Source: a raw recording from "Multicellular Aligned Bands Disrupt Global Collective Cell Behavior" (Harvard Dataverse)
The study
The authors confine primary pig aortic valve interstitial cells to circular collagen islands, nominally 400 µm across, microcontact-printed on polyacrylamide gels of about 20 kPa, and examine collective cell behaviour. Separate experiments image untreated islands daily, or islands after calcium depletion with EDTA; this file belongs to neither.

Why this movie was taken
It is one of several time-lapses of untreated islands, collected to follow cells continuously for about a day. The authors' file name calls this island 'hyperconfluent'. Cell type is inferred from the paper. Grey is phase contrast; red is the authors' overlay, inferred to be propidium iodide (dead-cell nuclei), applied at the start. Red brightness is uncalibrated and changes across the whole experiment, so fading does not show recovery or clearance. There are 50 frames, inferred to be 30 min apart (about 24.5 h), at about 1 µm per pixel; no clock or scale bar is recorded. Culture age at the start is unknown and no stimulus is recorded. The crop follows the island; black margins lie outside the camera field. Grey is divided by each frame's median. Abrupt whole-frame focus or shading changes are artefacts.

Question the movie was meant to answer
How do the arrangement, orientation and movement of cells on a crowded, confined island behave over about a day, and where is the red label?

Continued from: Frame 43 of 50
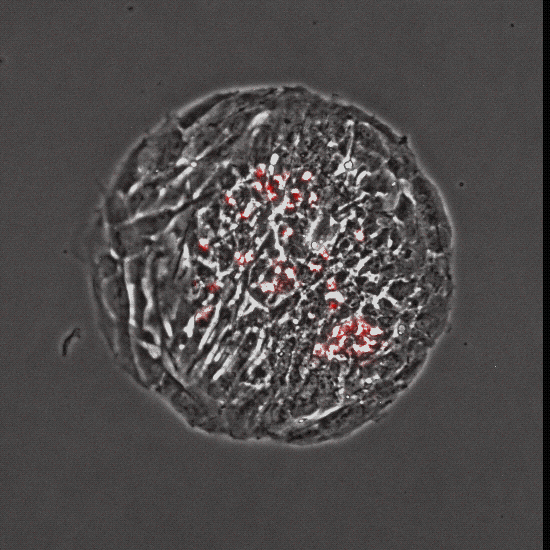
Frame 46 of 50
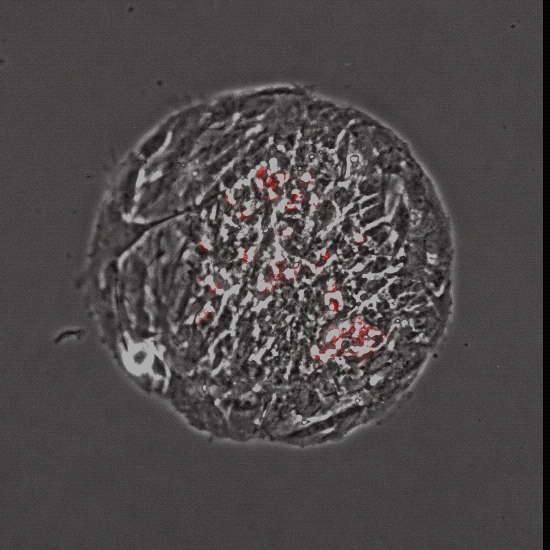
A living cell on the lower-left rim abruptly gives up its spread shape, so the flank that had been drawing into tension-bearing bundles is still releasing single cells into rounding. Spindles converge at that site until 30 min ago; now a large, very bright-edged round body with a dark centre sits there, with tapered processes still attached. Mitotic rounding is likely, and the dark centre could be condensed chromosomes, but detachment remains possible until it splits or respreads.

Nearby, the tall bundles lose their bright edges and flatter, broader cells take over, as if the bundle relaxed. Farther up, a forked cell keeps a taut process pointing inward, along the seam where the slanted upper-left cells meet the steeper ones below.

The newly labelled nucleus near the dense cluster persists beneath its bright neighbour, supporting a real death. The beaded body right of centre shrinks to a faint remnant within 30 min and is gone by 1 h, leaving neither clear daughters nor a new labelled nucleus. Ring and cluster stay put.

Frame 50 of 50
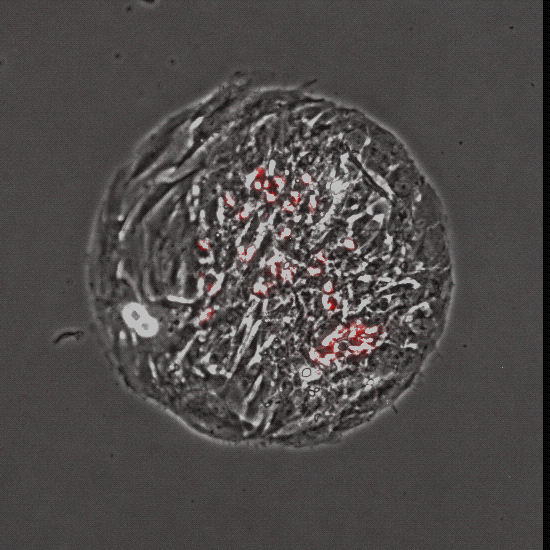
A living cell on the lower-left rim has most likely divided, and upper-left cells end the movie pulling into rim-parallel order. The rounded cell becomes two touching bodies within 30 min, and by 2 h they form a smooth pair with dark, possibly nuclear centres. The pair loses its trailing process and ends nearly 40 µm up the flank, most of that shift coming in the first 30 min. Unlike earlier pairs, it stays rounded for about 1.5 h, so the daughters are slow to re-adhere, or loosely held.

The taut process along the left seam thins and disappears while upper-left spindles form long nested arcs and a fringe spreads past the top edge. Diagonal spindles in the lower interior remain, while the upper-right rim, bundled along the edge at the start, is now mostly broad, flat cells. Boundary order is therefore still local, and it has moved.

A hazy body near the centre lasts about 1 h, then is gone; another appears beside the cluster, perhaps the same loose cell. No clear new death appears. Over the day, labelled cells stayed mainly interior and the ring held within a few micrometres, but the dense cluster crept about 24 µm toward the centre and stretched into a diagonal band. The living rim kept remodelling without whole-island rotation.

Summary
Valve interstitial cells crowd a confined disc, where adhesion, probable actomyosin tension, division and death compete for space. At 0 h the layer is full, best aligned along its upper-right rim, with dead cells already inside. Rim spindles repeatedly form edge-parallel arcs and loosen them, while thin fringes probe outward and retract. Over the day the upper-right bundle gives way to broad, flat cells, while the upper left keeps its order and the lower left gains some for a few hours. From about 5.5 to 8.5 h, cells near the rim round up in a wave; at 6 h three upper-right cells become pairs, and their respreading favours mitosis. Probable divisions continue on the left flank until about 23 h. Deaths are fewer: a granular interior body, seen from about 9.5 h, probably becomes labelled at 14–15 h, and one new labelled nucleus appears near 20.5 h. The island does not rotate as a whole, but the dense dead cluster creeps inward relative to the ring and stretches into a diagonal band. At 24.5 h, long arcs line the upper left while a rounded pair remains unspread.

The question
The movie answers this partly. Rim cells tend to align with the boundary, but that order is local and shifts: strong at the upper right early and largely lost there by the end (frames 1, 12, 21, 43, 50), kept at the upper left (frames 21, 39, 50). The interior holds small domains of differing orientation, including a diagonal one toward the lower right from the start that weakens late (frames 1, 21, 27, 50). Movement is mostly local remodelling plus slow inward drift of the dead cluster, without coherent rotation (frames 1, 19, 50). The label's location is clearer: scattered interior nuclei, a ring-shaped group and a dense cluster toward the lower right, with almost none at the rim. Label vanishes by frame 21 and returns in one step at frame 26, as in other islands, so its brightness gives no clearance or death rate. Bright phase highlights also hide it, so missing label in a bright rounded cell is weak evidence of life. Phase contrast alone cannot resolve layering or measure force.

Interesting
1. Dead cells drift inward. The cluster moves about 24 µm toward the centre, roughly 6% of the island's width. Several other peripheral labelled nuclei move inward by about 8–23 µm, though some go sideways, while the outline barely changes. Living cells could be contracting the interior or crowding it from the rim. I am moderately sure of the drift, less so of the cause. Nuclear tracking with and without blebbistatin or a division blocker would test this.

2. Rim order is lost on one side. The upper-right rim goes from strongly edge-parallel to almost no preference. Confined rat embryonic fibroblasts likewise lose circumferential order, but turn radial between 24 and 48 h, which needs contractility and cell–cell adhesion (PMC8478414). Here the cells flatten rather than turn radial, so local thinning after division or released tension is also possible. Confidence in the change is moderate to high, in the cause low. Actin imaging with EDTA or blebbistatin would help.

3. Labelling lags shape change. The granular body probably took about 5 h to become labelled, suggesting apoptosis followed by membrane rupture. Confidence is low to moderate, because tracking is imperfect, the label was not recorded for part of that time and highlights hide it. A live caspase-3/7 reporter with propidium iodide, plus caspase inhibition, would test it. Probable divisions mostly lie beyond half the radius, but so does about three quarters of the island's area, so a rim preference for division is not shown.

